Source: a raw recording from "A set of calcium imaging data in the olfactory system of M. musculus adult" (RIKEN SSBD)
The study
The authors use in vivo two-photon GCaMP imaging at several levels of the mouse olfactory system, from sensory neurons to mitral/tufted cells, to compare activity during nasal airflow and during odors.

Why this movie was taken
It is one of many repeated trials at different airflow rates (50, 200 and 300 among those listed, probably mL/min); this is rate 300, field anterior3, trial 4. It films olfactory sensory neuron axon terminals in olfactory bulb glomeruli of a living adult mouse. GCaMP variant and genotype are not recorded. Both panels show the same 509 x 509 µm field (1.99 µm per pixel). Left, gray: fluorescence, fixed contrast. Right: dF/F against the mean of 0-9 s; black no change, red +12%, yellow +32%, white +60% or more, blue -10%, cyan -20%. There are 104 frames, 0.429 s apart, 0.0 to 44.2 s, as a 3-frame running mean. Airflow times are not recorded; onset near 13 s is inferred from other trials of the series, and the end is unknown. There is no motion or bleaching correction, detector offset is not subtracted, and the scan is too slow to resolve sniffs; fast flicker or banding may be aliasing.

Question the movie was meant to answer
Does fluorescence in the sensory axon terminals change during nasal airflow at this rate and, if so, where and when?

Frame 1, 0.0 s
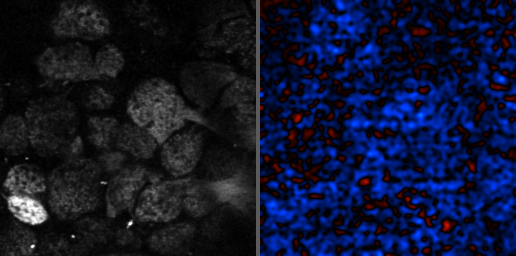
Olfactory sensory neurons in the nose send their axons into the bulb, where those expressing the same odorant receptor generally converge on the same glomeruli. GCaMP shows these glomeruli as rounded, mottled islands of packed terminals, many about 70-120 µm across. The dark gaps between them probably hold unlabelled juxtaglomerular cells, glia and vessels, and the tapering strands joining some glomeruli are probably incoming axon bundles.

In these neurons, odor binding raises cAMP and opens cation channels, and the resulting spikes let calcium into the terminals, driving glutamate release onto mitral and tufted cells and local interneurons. Other work shows that many sensory neurons also respond to mechanical pressure through the same cAMP cascade, so airflow alone could recruit some glomeruli; local inhibition through GABA-B and D2 receptors can restrain calcium entry into the terminals. The trial asks which glomeruli, if any, change with airflow.

The terminals now appear to be at rest, before the inferred onset. dF/F is patchy and mostly a few percent below the baseline mean, with no glomerulus standing out as a unit, so this slight deficit probably reflects noise or slow drift. The very bright small glomerulus need not be more active, since resting brightness also depends on GCaMP expression and axon density.

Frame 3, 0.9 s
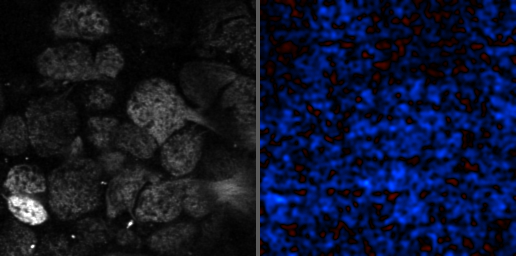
The sensory terminals stay at rest, with no glomerulus changing its calcium as a unit. The small positive patches at 0.0 s mostly fade or shift within a second, and they neither fill a glomerulus nor stop at its border. Spikes arriving in axons that share a receptor would be expected to raise calcium through much of their glomerulus, so these specks are better read as photon noise, and the faint horizontal rows as scan-related banding.

The deficit of a few percent persists and crosses glomeruli and the dark gaps alike. That argues against GABA-B or D2 inhibition of particular terminals and fits a field-wide drift, perhaps a slight focus shift or a slow rise in fluorescence later in the baseline window. Any airflow response will therefore need to follow glomerular outlines and outlast this flicker to be convincing.

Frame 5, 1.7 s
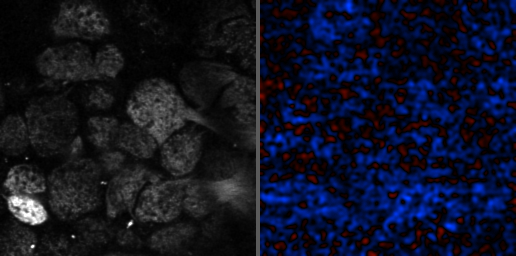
The sensory terminals still appear to be at rest, with no glomerulus raising or lowering its calcium as a unit. The deficit of a few percent lightens across the middle of the field by 1.7 s, but this broad band crosses several glomeruli and the gaps between them. Axons carrying different receptors would be unlikely to change together along scan rows, so the band more likely reflects slight brain movement from breathing or pulse, caught partway through a slow scan, or detector fluctuation. Slow drift alone therefore does not explain the whole baseline pattern.

The uppermost glomerulus sits a percent or two below the tissue in its own scan rows. Fewer spikes or presynaptic inhibition could lower calcium there, but this weak dip is not new: it was slightly deeper at 0.0 s and is easing with the rest of the field, so it is not evidence of either. Any spontaneous or breathing-driven firing in these axons is too small, or too fast for this scan, to show here.

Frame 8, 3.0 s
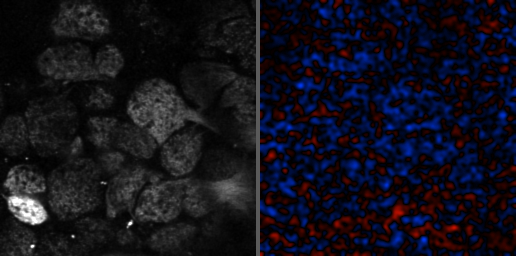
The sensory terminals show no convincing response over this interval, and the weak dip in the uppermost glomerulus has broken up into mixed flicker by 3.0 s, so sustained presynaptic inhibition there is unlikely.

The lower glomeruli, a few percent below baseline at 1.7 s, move toward or slightly above it by 3.0 s. This rise runs across several glomeruli and the dark tissue between them, so it does not look like one receptor-defined set of axons firing together. The strongest patch lies at the edge of a lower glomerulus, by the dark cleft, with a small negative area nearby. A slight shift of the brain, from breathing or pulse, could move bright terminals into a formerly dark pixel and produce such a pair without any calcium change. A brief streak along the upper edge of a lower glomerulus at 2.1-2.6 s may have the same cause. Weak, shared firing driven by resting breathing cannot be excluded, but nothing here singles it out.

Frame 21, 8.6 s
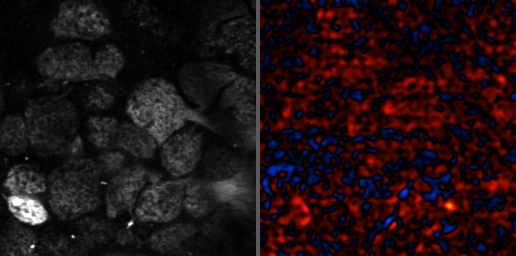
The sensory terminals still show no receptor-specific response, but fluorescence creeps up across most of the field, from mostly just below the baseline mean at 3.0 s to mostly just above it by 6.9-7.7 s. Glomeruli with different receptors and the dark tissue between them rise together, before the inferred airflow onset. This supports the earlier suggestion of a slow rise within the baseline window, probably from focus or signal drift, although weak shared spontaneous input cannot be excluded.

The large pear-shaped glomerulus looks slightly more positive at 7.7-8.6 s, but its neighbours rise too. Unsubtracted detector offset would make a shared drift look weaker in dark tissue, so selective calcium entry is not established.

At 8.6 s, a rise along one edge of the brightest glomerulus accompanies a dip at its neighbour's upper rim. Both signs were reversed at 6.0 s, as expected if the brain shifts back and forth slightly, not if terminals fire.

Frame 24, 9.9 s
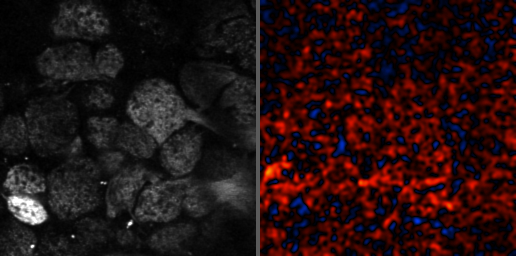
The sensory terminals still show no receptor-specific response, and the sharpest changes here come from the bulb shifting slightly under the scan. The pair seen at 8.6 s reverses by 9.4 s: the brightest glomerulus now loses signal along the same side edge that had gained it, while its neighbour's upper rim rises to roughly 15-25%. Calcium entering that neighbour's terminals would be expected to fill more of the glomerulus, and most of it stays near the flicker. The lower part of the field moves together by less than half a micrometre, as breathing, pulse or a postural movement could cause.

A hot spot of about 10% in a small glomerulus beyond the cleft outlasts this reversal, so displacement alone does not explain it; it covers only a short streak of terminals and is not a response of the whole glomerulus.

The lower glomeruli and the tissue between them also become slightly more positive together, continuing the unselective upward drift. Weak shared input to the axons remains possible, but the rise precedes the inferred airflow onset and follows no single glomerulus.

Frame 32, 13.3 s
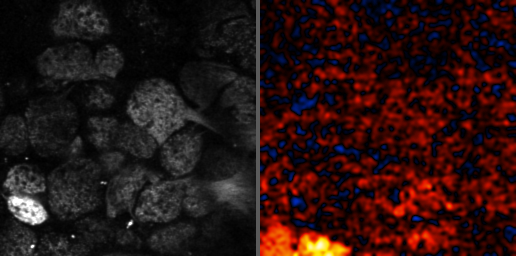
Sensory axons supplying two neighbouring glomeruli at the lower edge of the field now load their terminals with calcium, the first convincing response in this trial. Nothing stood out there at 12.9 s. By 13.3 s the corner glomerulus is up by roughly 10-25%, and the one beside it by roughly 30-45%, with its terminals visibly brighter in raw fluorescence. The rise fills the visible part of each glomerulus and has no paired dip, so calcium entry explains it better than brain movement.

The timing matches the inferred airflow onset, so flow has probably made these neurons fire, through mechanical pressure or trace odor in the air. The differing sizes could reflect receptor type or indicator level. The very bright glomerulus just above stays near baseline, confirming that resting brightness does not predict responsiveness. A weak rise in another lower glomerulus is still uncertain.

Averaging blurs the onset by about one frame, and rows scanned earlier may show a response later, so other glomeruli cannot yet be called unresponsive.

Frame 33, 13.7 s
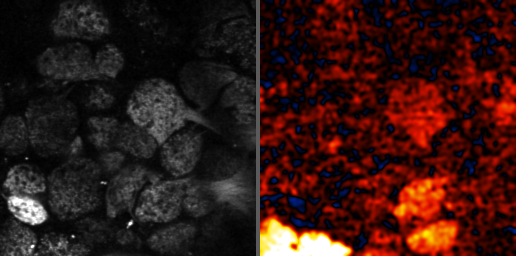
Calcium entry into the sensory terminals is growing steeply and now involves more glomeruli. The corner pair climbs from roughly 10-45% to about 50-60% or more across most of its visible area. The difference within the pair holds up in raw fluorescence, where the member beside the corner has risen about twice as far above rest, so its axons respond faster or its indicator reports a larger change. The weak rise left uncertain at 13.3 s is now a clear response: two lower glomeruli beyond the cleft reach roughly 15-25%, each within its own outline. The large pear-shaped glomerulus rises by about 8%, and part of the far edge by about 10%.

The dark tissue and many neighbours stay near baseline, which argues against drift or movement and fits receptor-dependent recruitment by flow or trace odor. The very bright glomerulus remains unresponsive although it shares scan rows with a responder, so scan timing cannot explain that contrast, though saturated indicator could hide a rise. The later appearance of the pear-shaped glomerulus may reflect scan order or weaker drive, and averaging stretches the rise.

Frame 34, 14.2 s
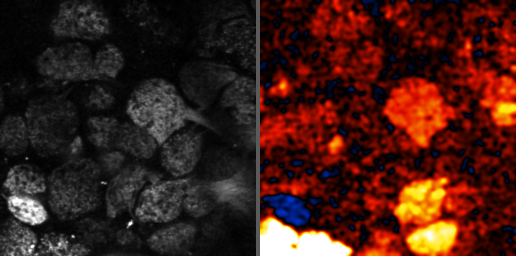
Calcium keeps building in the sensory terminals, and one glomerulus begins to move the opposite way. The pear-shaped glomerulus rises to about 15% and fills its outline, while its tapering strand stays near baseline. If that strand is its axon bundle, calcium is entering mainly at the terminals. The two lower glomeruli beyond the cleft reach roughly 30-45%. At the far edge, a fast-rising area (about 25-30%) adjoins a slower one (about 13%), probably two glomeruli with different receptors. Two small spots on the opposite side also strengthen, perhaps small glomeruli joining in.

The very bright glomerulus slips to about 4% below baseline across most of its area. The dip is small but fills the outline, and it runs against the rise of its neighbours. The bright glomerulus above it does not fall with it, which weakens a focus shift as the cause. Less tonic firing is possible, as is GABA-B or D2 inhibition of its terminals, but a local shift or detector effect is not excluded.

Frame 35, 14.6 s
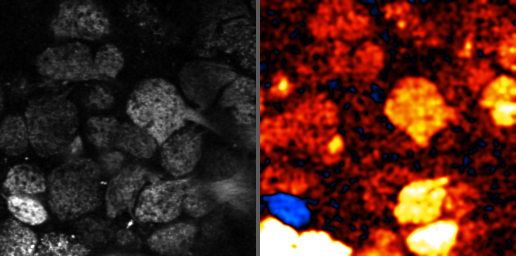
Calcium is still accumulating in the sensory terminals, and recruitment is broadening to weaker glomeruli. The pear-shaped glomerulus reaches about 20-25%, with the rise now extending into the base of its strand but not along it. The two glomeruli beyond the cleft climb to about 35-50% or more, and a smaller one beside them, toward the streaked tissue, joins at about 12%. Both far-edge glomeruli strengthen, the fast one to about 45% and the slow one to about 27%. The two small spots grow in place to about 25-30%, so they are real responses; one matches a small bright wedge beside a large dim glomerulus.

That dim glomerulus, its neighbour and the uppermost glomeruli now show weak rises near 10%, roughly within their outlines. These probably reflect less sensitive receptors or weaker drive, although some drift may contribute.

The very bright glomerulus deepens to about 10% below baseline, filling its outline, while the one above rises slightly. That further weakens a simple lateral shift and favours a true calcium fall, through less tonic firing or presynaptic inhibition; the movie cannot separate these.

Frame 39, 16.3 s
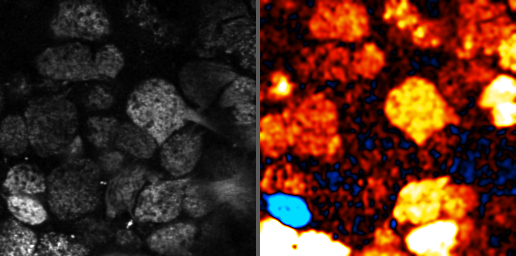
Sensory terminals in different glomeruli now follow different time courses. In the pear-shaped glomerulus, calcium levels off near 30% by about 15.4 s, while both far-edge glomeruli keep rising to roughly 50-60%, the slow one catching up. The upper glomerulus beyond the cleft instead peaks around 15.0-15.4 s and slips to about 35-40%, and the small wedge also fades; the smaller glomerulus beside it, toward the streaked tissue, is still climbing past 20%. The corner pair and the lower glomerulus beyond the cleft sit at the dF/F display limit, but their raw fluorescence shows the pair peaking at about 14.6-15.4 s and starting to slip, while the lower glomerulus still climbs. Declines this early probably reflect sensory adaptation, in which calcium-calmodulin desensitises the transduction channels (PMC7198493), or growing presynaptic inhibition.

Weaker glomeruli along the upper edge still strengthen to about 15-20%, with hotter clumps in a sparsely labelled cluster. Tissue between glomeruli eases back toward baseline, so upward drift cannot explain their rise.

The very bright glomerulus falls steadily to about 20-25% below baseline, implying sustained suppression of resting calcium, through less tonic firing or inhibition at its terminals.

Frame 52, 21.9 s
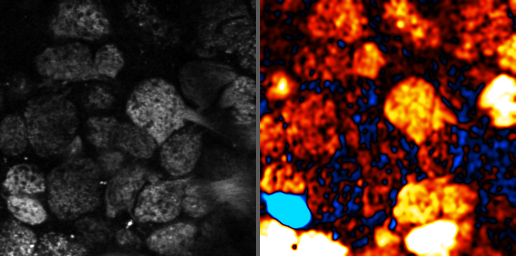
The sensory input has settled into a sustained pattern, suggesting that airflow is still driving these axons, but its strength is being retuned glomerulus by glomerulus. Raw fluorescence shows the corner pair losing about a third of its peak rise, as adaptation or presynaptic inhibition would produce, whereas the lower glomerulus beyond the cleft edges higher. The slow far-edge glomerulus climbs to about 60% or more, while its fast neighbour passes its peak near 18 s.

Weaker responders diverge too. The large dim pair fades from about 12-17% to 8-12% and the pear-shaped glomerulus to about 25%, whereas a small second-row glomerulus holds near 15-20%, and two small ones near the lower edge and beside the upper glomerulus beyond the cleft hold or rise to about 25%. Tissue between glomeruli drops a few percent, so drift may add to the fading.

The pear's strand turns positive beside a thin negative edge; slight displacement fits better than calcium in its axons. The suppressed glomerulus keeps darkening, to about 40% below rest in raw fluorescence, even as the excited pair beside it declines. Its suppression therefore does not simply track its neighbours, and GABA-B inhibition here acts mostly within a glomerulus (PMC7335155), so reduced firing of its own axons becomes more likely.

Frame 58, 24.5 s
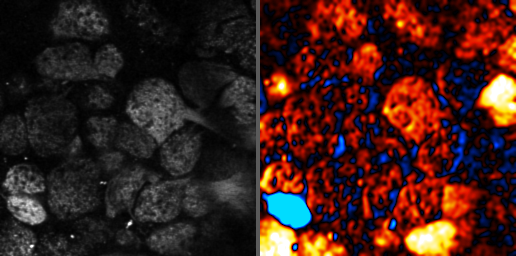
Calcium is now leaving the sensory terminals, and responders with different receptors decline together, so airflow has probably stopped near 23 s, about 10 s after onset. The excitation holds to about 22.7 s, then falls quickly from 23.2-23.6 s: the pear-shaped glomerulus drops from about 25% to near 11%, and the upper glomerulus beyond the cleft from about 24% to below 10%. Tissue in the lower middle of the field does not fall with them, so a general drift or bleaching is a poor explanation. Without new spikes, pumps and exchangers would clear calcium, while slow release from GCaMP stretches the decay.

The rates differ. The corner glomerulus is still near 50%, but the other member of the pair, which rose faster at 13.3 s, has already dropped to roughly 20-35%. The slow far-edge glomerulus stays near 50-60% while its fast neighbour falls to about 35%, suggesting slower transduction or clearance in the slow one's axons.

The suppressed glomerulus turns as well. Its raw fluorescence bottoms out near 42% below rest at about 22.7 s and has risen to about 35% below by 24.5 s, so whatever holds its calcium down lifts as the excitation ends.

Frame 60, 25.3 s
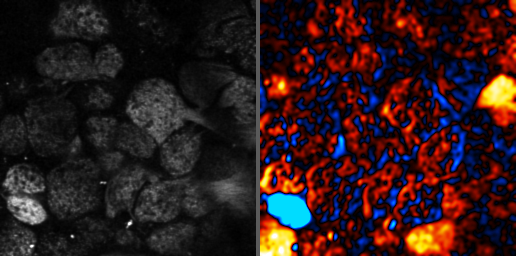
Calcium clearance is well advanced, and its speed depends on the glomerulus more than on the size of its response. The glomerulus beside the corner, one of the strongest responders, is already down to a few percent, while the corner glomerulus still holds roughly 30-45%. At the far edge, the fast glomerulus drops to about 15%, whereas its slow neighbour, from a similar peak, stays near 35-40%. Indicator kinetics should be alike in these neighbours, so slower transduction or calcium extrusion in particular axons is the better explanation.

The pear-shaped glomerulus drops from about 11% to a few percent, leaving mainly a rim spot and a curved line beside small dips, which fit slight displacement better than persistent firing. The upper-edge glomeruli break up into mixed signs. The lower glomerulus beyond the cleft falls from about 45% to roughly 20-25%.

Tissue around the pear's strand turns slightly more negative, so drift probably adds a few percent to the decline. The suppressed glomerulus is still below the dF/F display limit, but its raw fluorescence has climbed to about 30% below rest, a recovery running alongside its neighbours' decay. Its upper neighbour keeps a rim-like rise, possibly displacement.

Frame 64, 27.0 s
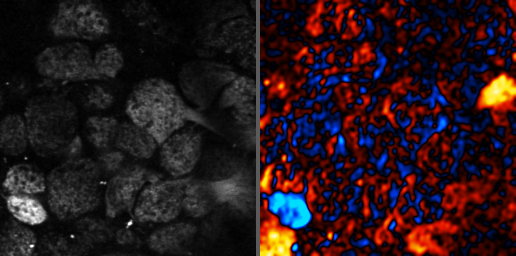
Calcium continues to return toward rest in the suppressed glomerulus. Its raw fluorescence has been climbing steadily since about 23.6 s, and it crosses the -20% display limit at 26.2-26.6 s, so that by 27.0 s its interior is patchily about 12-18% below baseline. This reversal argues against bleaching as the main cause of the dip. Recovery began with the decline of the excited glomeruli but runs more slowly, passing halfway near 26.6 s against 24-25 s for most of them. Tonic spiking may be resuming, or GABA-B or D2 inhibition of its terminals easing.

Among the excited terminals, clearance has slowed and rates separate. The lower glomerulus beyond the cleft falls from 20-25% to about 10%, and the corner glomerulus to about 30%. The slow far-edge glomerulus stays near 35%, while its fast neighbour has dropped to about 5%. Any lingering odor would have to act on one receptor type and spare the other, so prolonged transduction or slower calcium extrusion in those axons is at least as likely.

The weak rise that remains beyond the cleft lies in the small glomerulus beside the upper one, at about 6%, and merges with the neighbouring streaked tissue; it crosses that border and so probably includes slight displacement or drift.

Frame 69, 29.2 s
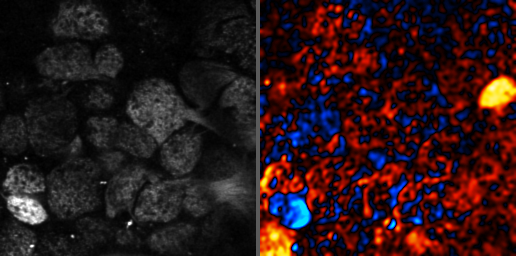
Calcium is still leaving the excited sensory terminals at unequal rates. The lower glomerulus beyond the cleft shrinks to patches near 10%, and the corner glomerulus eases to roughly 20-25%. The slow far-edge glomerulus stays near 35%, about 6 s after the inferred end of airflow, with its fast neighbour almost at rest beside it. A hold this long outlasts typical GCaMP decay, and the two share the same indicator, so prolonged transduction, receptor-specific lingering odor or slow calcium extrusion is more likely than slow indicator release.

The suppressed glomerulus continues to recover, but unevenly: most of its interior rises to about 8-10% below baseline, while one side stays near 15-20%. Inhibition may be easing or tonic firing resuming, but displacement could add to the asymmetry, since its upper neighbour's rise remains rim-like.

The large dim glomerulus, a weak responder earlier, now dips about 2% on average across much of its outline. This may be an undershoot from reduced firing or presynaptic inhibition, but it is very small. The streaked and dark tissue on the opposite side drifts up together, so field drift is not uniform.

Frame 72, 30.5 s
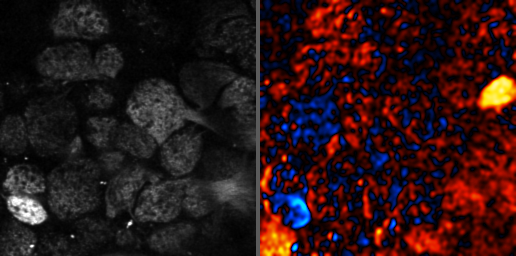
The strongly driven sensory terminals now clear calcium at very different speeds. The slow far-edge glomerulus barely changes, staying near 35% more than 7 s after the inferred end of airflow, while the corner glomerulus eases to roughly 15-25%. Because the far-edge signal has levelled off rather than kept decaying, prolonged transduction or lingering odor in those axons remains likelier than slow GCaMP release, although slow calcium extrusion is still possible.

The suppressed glomerulus continues to recover unevenly. Much of its interior is now only several percent below baseline, but a crescent along one side stays near 13-15%. Restored spiking or easing inhibition would be expected to spread more evenly through terminals sharing a receptor, so slight displacement probably adds to that crescent.

The small dip in the large dim glomerulus persists, so it is not flicker; reduced firing or presynaptic inhibition is possible. The streaked, probably axon-rich tissue and the dark tissue around it rise together to about 5-8%, better explained by focus drift than by axonal firing.

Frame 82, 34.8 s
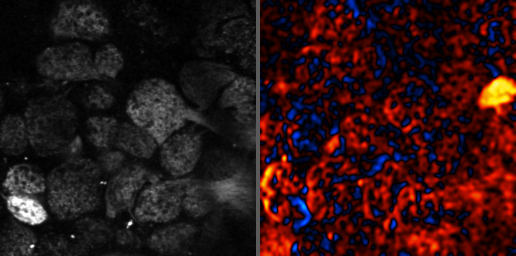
The suppressed glomerulus has largely regained its resting calcium. Its interior rises from several percent below baseline to about baseline by 33.5-34.8 s, so tonic firing has probably resumed or GABA-B/D2 inhibition has lifted. The negative crescent narrows but persists along one side, while the opposite rims of this glomerulus and its upper neighbour turn positive. That pairing strengthens the case for a lasting sideways shift of the bulb, here of about 1 µm, rather than continued inhibition of some terminals.

The corner glomerulus keeps clearing calcium, to roughly 10%, yet the slow far-edge glomerulus stays near 30%, almost 12 s after the inferred end of airflow. Prolonged transduction, slow calcium extrusion or lingering odor remains plausible. A focus change could contribute to so flat a plateau, but the adjoining far-edge glomerulus sits near 5%, so it would have to be very local.

The large dim glomerulus loses most of its small dip after 32.6 s. Returning activity is possible, but nearby tissue also drifts upward, so a true calcium undershoot remains unproven.

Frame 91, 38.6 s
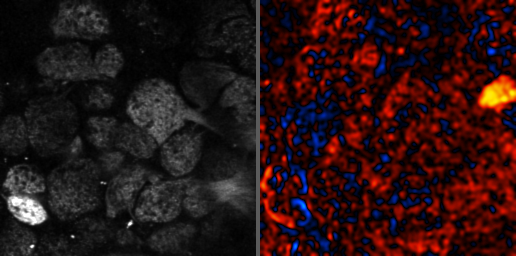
The corner glomerulus finishes clearing its calcium: its remaining 10% or so breaks up into flicker by about 37.3-38.6 s, so pumps and exchangers have brought these strongly driven terminals back near rest about 15 s after the inferred end of airflow. The slow far-edge glomerulus is the clear exception, easing gradually from about 30% to 25%. Its signal still fills the visible outline with no paired dip, so prolonged transduction, lingering odor or slow calcium extrusion remain plausible, though a focus change that exposes brighter terminals is not excluded.

Patches slightly below baseline reappear in the large dim glomerulus, but its average is within about 1% of rest. That is too little to separate weak presynaptic inhibition or reduced firing from drift.

The formerly suppressed glomerulus stays near baseline inside, with no clear overshoot. Its opposed positive rim and negative crescent persist, consistent with the bulb remaining slightly displaced.

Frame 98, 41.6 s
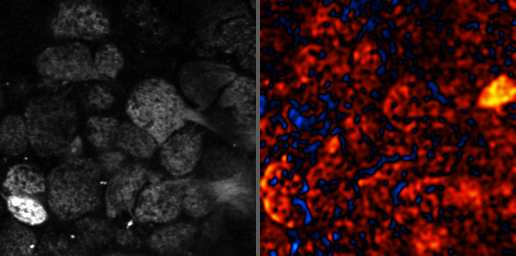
The sensory terminals are mostly back near rest, with no new coordinated response like that at 13.3 s. The slow far-edge glomerulus still holds calcium near 25%, about 18 s after the inferred end of airflow. Prolonged transduction, slow extrusion or lingering odor in those axons could explain this, as could a lasting local focus change.

Two earlier responders carry small rises. The wedge beside the large dim glomerulus stays about 6-9% above baseline, with spots near 15%, little changed from 38.6 s, and part of the lower glomerulus beyond the cleft gains a few percent from 40.3 s, to about 10%. Breathing or residual odor could be weakly re-exciting these axons, but the streaked tissue is raised by a similar amount, and a negative line beside a positive one appears along the nearby glomerular edges at 41.6 s, so drift and displacement are at least as likely.

The large dim glomerulus is back at about baseline apart from small patches, and the formerly suppressed glomerulus stays at or slightly above baseline inside, with no renewed inhibition evident.

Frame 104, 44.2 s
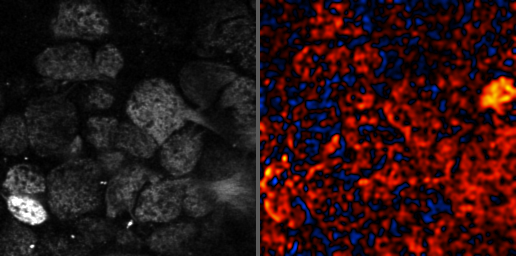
The sensory terminals end the trial mostly back at rest, and the possible late re-excitation does not hold. In the lower glomerulus beyond the cleft, the rise of about 10% slips back to about 5% by 43.8-44.2 s, and the wedge weakens too. The negative line along nearby glomerular edges is gone by about 42.5 s, as expected from brief displacement, while weak breathing-driven firing remains possible.

A patch a few percent below baseline grows on one side of the upper glomerulus beyond the cleft. It covers only part of the outline, so slight movement is likelier than presynaptic inhibition. The formerly suppressed glomerulus is a few percent above baseline overall, with its bright rim still paired with a fading crescent.

The slow far-edge glomerulus stays near 20%, about 21 s after the inferred end of airflow; its cause remains unresolved.

Overall, this trial shows glomerulus-specific excitation and one reversible suppression around the inferred airflow period, but cannot separate mechanical drive from trace odor.

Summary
Olfactory sensory neurons sharing a receptor generally converge on the same glomeruli, where spikes admit calcium into their terminals and drive glutamate release. GCaMP reports that calcium. From 0 to 12.9 s the terminals showed only flicker, slow upward drift and slight displacement. At 13.3 s a corner pair of glomeruli began to load calcium, joined by 13.7-14.6 s by the glomeruli beyond the cleft, the pear-shaped glomerulus, two far-edge glomeruli and weaker responders. The strongest reached the 60% display limit or more. One very bright glomerulus fell instead, from about 14.2 s to about 40% below rest in raw fluorescence. The corner pair and the upper glomerulus beyond the cleft peaked near 15 s and then lost about a third or more of their rise, probably through adaptation or presynaptic inhibition, while the lower glomerulus beyond the cleft and the slow far-edge one kept building. Excitation collapsed from about 23.2 s, probably as airflow ended and pumps and exchangers cleared the calcium. The suppressed glomerulus began to recover at the same time, by 23.6 s, and was about at baseline by 34 s. Only the slow far-edge glomerulus stayed clearly raised, near 20% at 44.2 s.

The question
Partly answered. Terminal fluorescence clearly changes, glomerulus by glomerulus, during the probable airflow period. The rises start at 13.3 s, are widespread by 14.6-16.3 s, persist to about 22.7 s and mostly decay by 25-29 s. They are strongest in the corner pair, the lower glomerulus beyond the cleft and the far-edge pair, moderate in the pear-shaped glomerulus, and weak along the upper edge. One glomerulus decreases. The 9.9 s and 16.3 s frames show the contrast best, with outlines filled while tissue between stays near baseline. Airflow times are not recorded, so the link to flow rests on an inferred onset, but the other three trials at this rate start in the same frame and give much the same pattern. One trial cannot show rate dependence; single trials of this field at 200 and 50 suggest it, with excitation at 50 collapsing early in several glomeruli. None of this separates mechanical drive from trace odor.

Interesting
1. The brightest resting glomerulus is suppressed beside the strongly excited corner pair. I am confident of the fall: it fills the outline, reverses, and repeats at about 40% in all trials at 300 and at 200, and about 20% at 50. The cause is open. It deepens while the corner pair declines, and at 50 it persists after the pair has mostly faded, and GABA-B inhibition here is reported to be largely within a glomerulus (PMC7335155), so loss of tonic firing in its own axons seems likelier than inhibition by its neighbours. Recordings from the matching sensory neurons, with local GABA-B and D2 antagonists, would test this.

2. The slow far-edge glomerulus stays raised about 21 s after the inferred end of airflow, while its immediate neighbour, with a similar peak, clears within about 4 s. Prolonged transduction, receptor-specific lingering odor or slow calcium extrusion could explain it. It is also slow to rise, and the late signal recurs in the other trials, so a chance focus change is unlikely. Longer recordings and filtered air would help.

3. Responders differ in time course: the corner pair and the upper glomerulus beyond the cleft peak near 15 s and decline, while the lower glomerulus beyond the cleft and the slow far-edge one keep building. Receptor-specific adaptation or inhibition is possible. Confidence is good for the pattern, which repeats, and low for the mechanism. Repeated trials across flow rates, with transduction blocked or CNGA2 removed, would test its origin.

